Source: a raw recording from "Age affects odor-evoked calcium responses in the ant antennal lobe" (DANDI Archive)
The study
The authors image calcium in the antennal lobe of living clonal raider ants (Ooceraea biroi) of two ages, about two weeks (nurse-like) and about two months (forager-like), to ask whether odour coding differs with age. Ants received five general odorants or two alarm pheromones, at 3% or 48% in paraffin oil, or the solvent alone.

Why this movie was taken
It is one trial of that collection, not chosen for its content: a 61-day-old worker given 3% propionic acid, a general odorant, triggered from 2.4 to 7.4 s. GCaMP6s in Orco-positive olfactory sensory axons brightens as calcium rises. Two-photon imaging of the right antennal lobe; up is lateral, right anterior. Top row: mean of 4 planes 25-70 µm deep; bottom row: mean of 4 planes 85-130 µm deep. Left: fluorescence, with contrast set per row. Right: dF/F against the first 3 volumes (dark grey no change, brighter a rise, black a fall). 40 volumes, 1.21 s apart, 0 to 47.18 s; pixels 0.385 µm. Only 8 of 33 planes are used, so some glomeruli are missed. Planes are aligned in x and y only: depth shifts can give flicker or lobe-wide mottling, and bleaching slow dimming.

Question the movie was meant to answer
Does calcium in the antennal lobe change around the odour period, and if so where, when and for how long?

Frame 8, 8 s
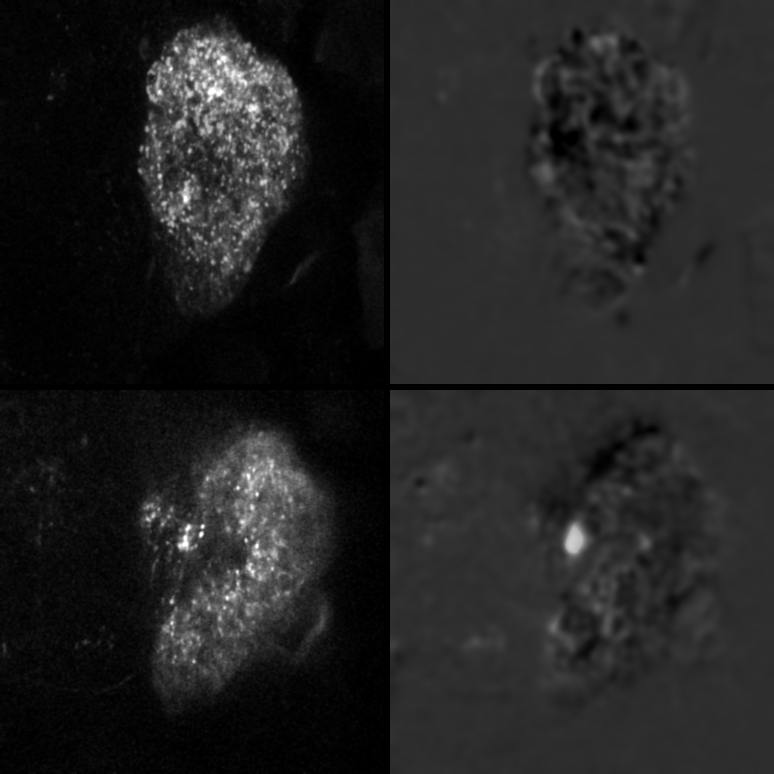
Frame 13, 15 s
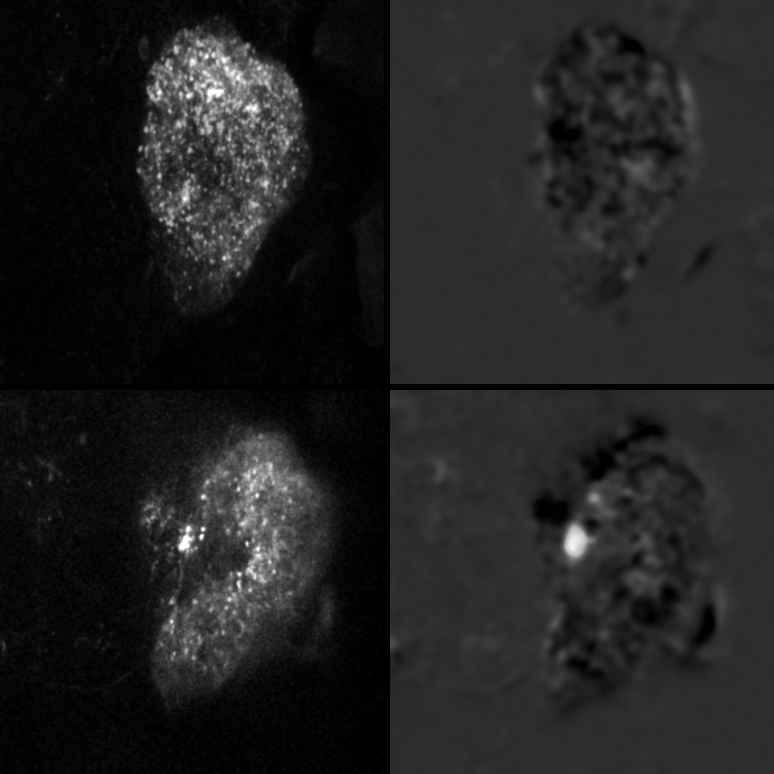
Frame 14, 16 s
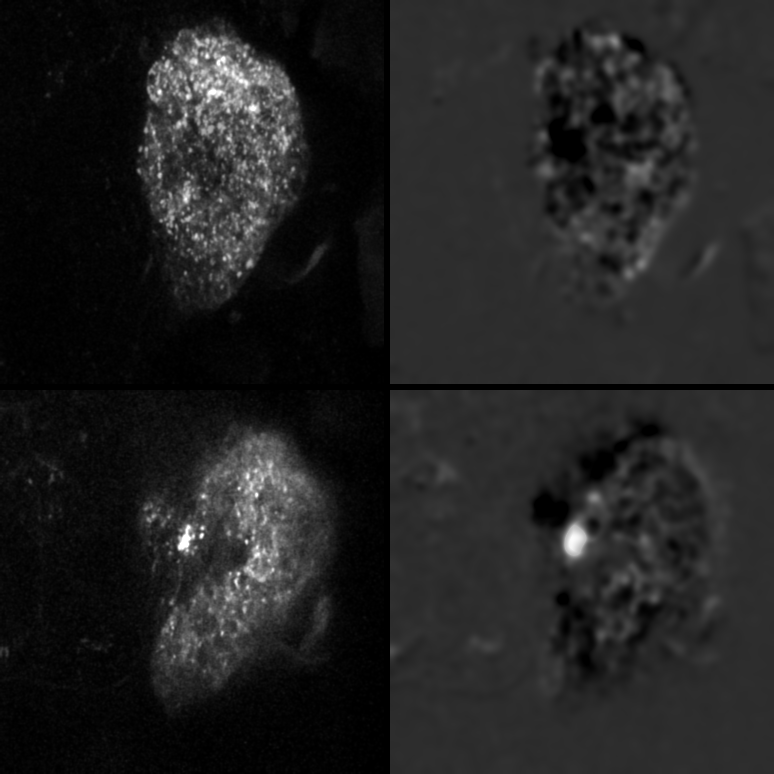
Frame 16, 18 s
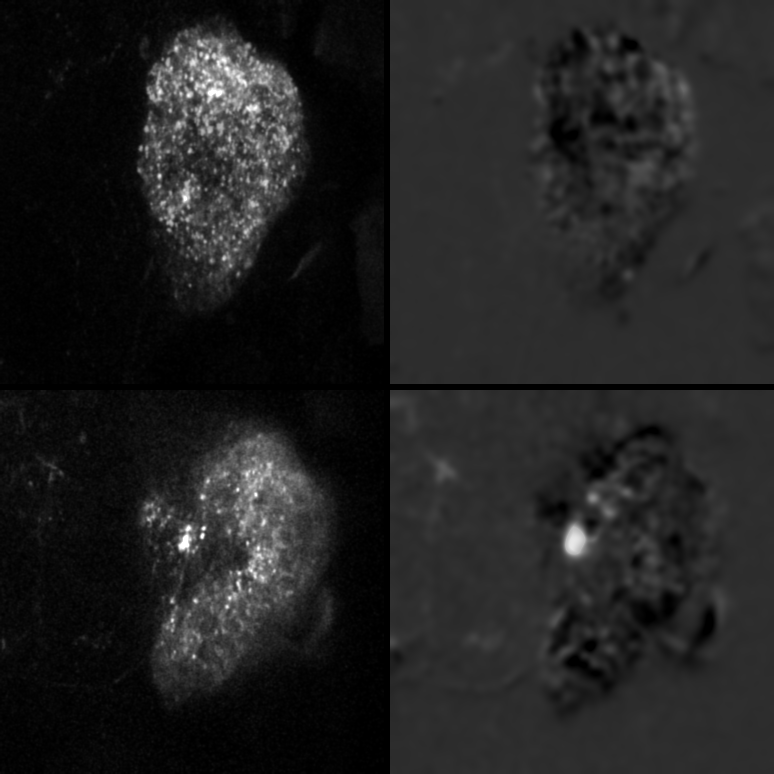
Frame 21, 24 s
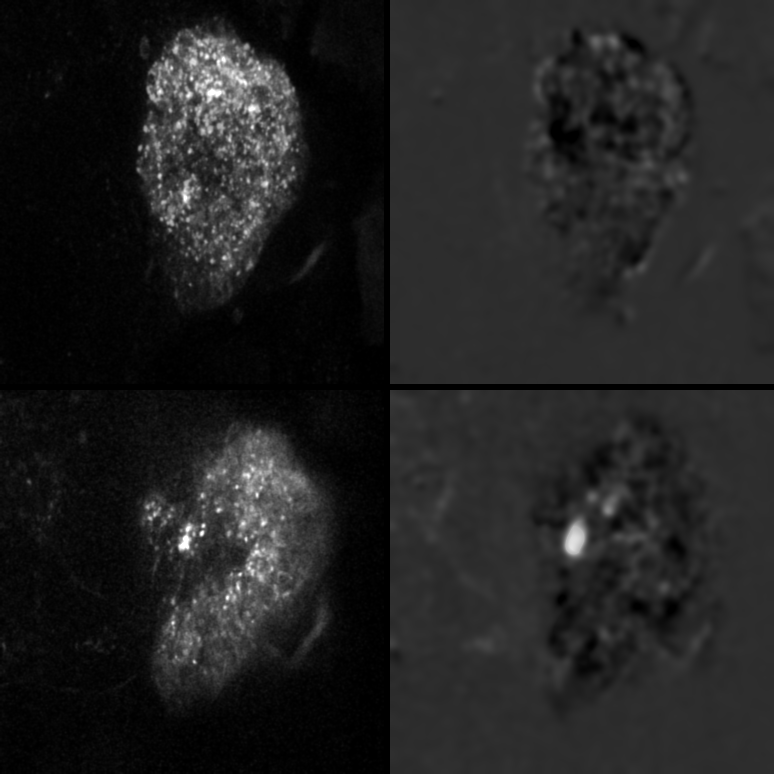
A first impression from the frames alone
Sensory-terminal calcium stays near maximal for about 40 s after a 5 s odour trigger. Seen: the patch stays bright in dF/F and its axon endings stay bright in raw fluorescence in every volume to the end of the recording. It keeps its place through many reversible brain movements, with no steady decline (about 120% above baseline at 8.5 s, about 185% at 47 s by the notes). Known: GCaMP6s usually loses much of its signal within seconds once calcium falls, so slow indicator decay alone does not fit. Inference: odour may cling to the antenna, one receptor type may keep firing after offset, terminals may clear calcium unusually slowly, or presynaptic calcium may enter a self-sustained state. A plateau in one input channel could act as a short-term trace of a past odour.

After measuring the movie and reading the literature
A smell input stays bright after the odour
In one trial of one ant, a small cluster of smell-sensing nerve endings brightened around a 5-second odour puff and stayed bright to the end of the film about 40 seconds later, but a second trial with the same odour faded, and in two other trials of that ant the cluster was already bright before the odour.

What speaks against the finding comes first. The 40 s hold is seen in 1 of 2 propionic acid trials of one ant; in the other the same cluster rose about 25% and faded with a time constant of 15-40 s. None of 2 other ants given the odour showed it, perhaps for lack of the right planes. Solvent trials, trial order, full depth stacks and an odour measurement were not available.

In the movie itself the observation is real. A small group of sensory endings, deep and posterior in the antennal lobe, creeps up in frames 3-5, jumps at 6 s, peaks at +142% at 15.7 s, sags, and ends near +110%. Pixels that never clip behave alike; the fitted decay is at least about 75 s, and a plateau cannot be told from a slow fall. Equal patches elsewhere never exceed +14% early or +39% late. Frames where the lobe sits as at baseline still read +79% or more, and a neighbouring glomerulus stays flat or dims. Some puncta just outside the patch do change, by -30 to +107%. Averaging four planes 15 um apart could not make this rise, but it could make part of the brightness differences between trials. A second late patch is depth motion.

The first reader could not know that in 2 of 3 trials of this ant the cluster is already bright before odour: 1.6 and 1.9 times its surroundings, against 0.96 here at baseline and 1.80 on the plateau, in pixels unclipped in all three. The signal is large here because it began low. Against the immediate neighbourhood one of the two differences is not exceptional.

Both propionic trials, and not the ethanol trial, start to rise at frames 3-5. That favours an odour response, though so early a start leaves room for drift. Cause is untested: slow terminal calcium, carried-over or spontaneous activity, and lingering odour all fit. Slow dye alone fits badly, since a branched cell in another movie dims by half in about 6 s, but it is another cell type.

The passages of the source paper that I read do not report it. In fruit flies, calcium in this same compartment outlasts a 5 s odour by tens of seconds through internal stores and can run into the next stimulus. Another fly study found no odour memory in these axons. This is therefore an unrepeated ant example of a known kind, not evidence for a memory trace.

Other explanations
Depth shift as cause of the patch: <5%. As cause of the between-trial baseline difference: perhaps 25% (planes 15 um apart; lobe images correlate 0.79 and 0.62).
Display ceiling: not the plateau, which survives in unclipped pixels. It did help make the ceilings look matched across trials (17-18% of core pixels clipped at frames 8-14 in both propionic trials); unclipped ratios are 1.78-1.80 (this trial), 2.00 (34725 peak) and 1.90 (ethanol baseline), so similar, not equal.
Saturated GCaMP hiding a fall: possible, untested.
Slow dye alone: unlikely; a branched cell in rec_16043767 fell from 259 to 115 raw units in about 6 s, though it is a different cell type and recovered in a different movie.
Spontaneous switch or drift: about 30%. For: early start, bright before ethanol and before the other propionic trial. Against: steep jump at frame 6, early rise in both propionic trials.
Lingering odour: about 20%; no odour measurement in Methods read. Against: the second trial fades in 20-30 s.
Injured or loaded axons: possible; it was dim at this trial's start. Trial order unknown (only t136 given for this file).

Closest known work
Nearest, opened: PMC3226658: in Drosophila Orco axon terminals a 5 s odour gives calcium responses of about 40, 67 or 90 s by odour at first application, with a delayed store-dependent component, shrinking on repetition; at 1-min intervals an octanol response ran into the next stimulus. Same: compartment, stimulus length, tens of seconds, delayed growth, trial-to-trial change. Left as new: an ant, propionic acid, one glomerulus-sized cluster, and a starting level that differs between trials.
PMC5960692 (opened): fly ORN axons, 27% 'prolonged' responses, propanoic acid in the panel; positive responses in most glomeruli returned to baseline within the 20 s recording and ORNs held no odour memory, which counts against the memory reading.
PMC9925048 (opened): locust ORN firing motifs, including delayed; no 40 s plateau in passages read.
PMC13066794 (opened): long inverted post-odour activity in locust AL and mouse bulb; second-order in locust.
PMC13733831 (only its abstract was readable): spontaneous calcium events in developing O. biroi sensory neurons, not adults.
PMC10334690 (guessed id for the earlier ant study): not in the collection.

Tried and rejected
Depth-shift account of the main patch (rejected). Clipping account of the plateau (rejected). My own earlier 'tau above 100 s' (weakened to about 75 s or more after bootstrap) and 'matched ceiling' (weakened: partly clipping). Repeated frames: no identical neighbours. Second late patch as a slow responder (rejected: tracks motion component 1). Shallow responder in this movie: max early +17%. Searches for supersustained responses, bistable olfactory neurons, olfactometer tails and ant time courses gave nothing closer.

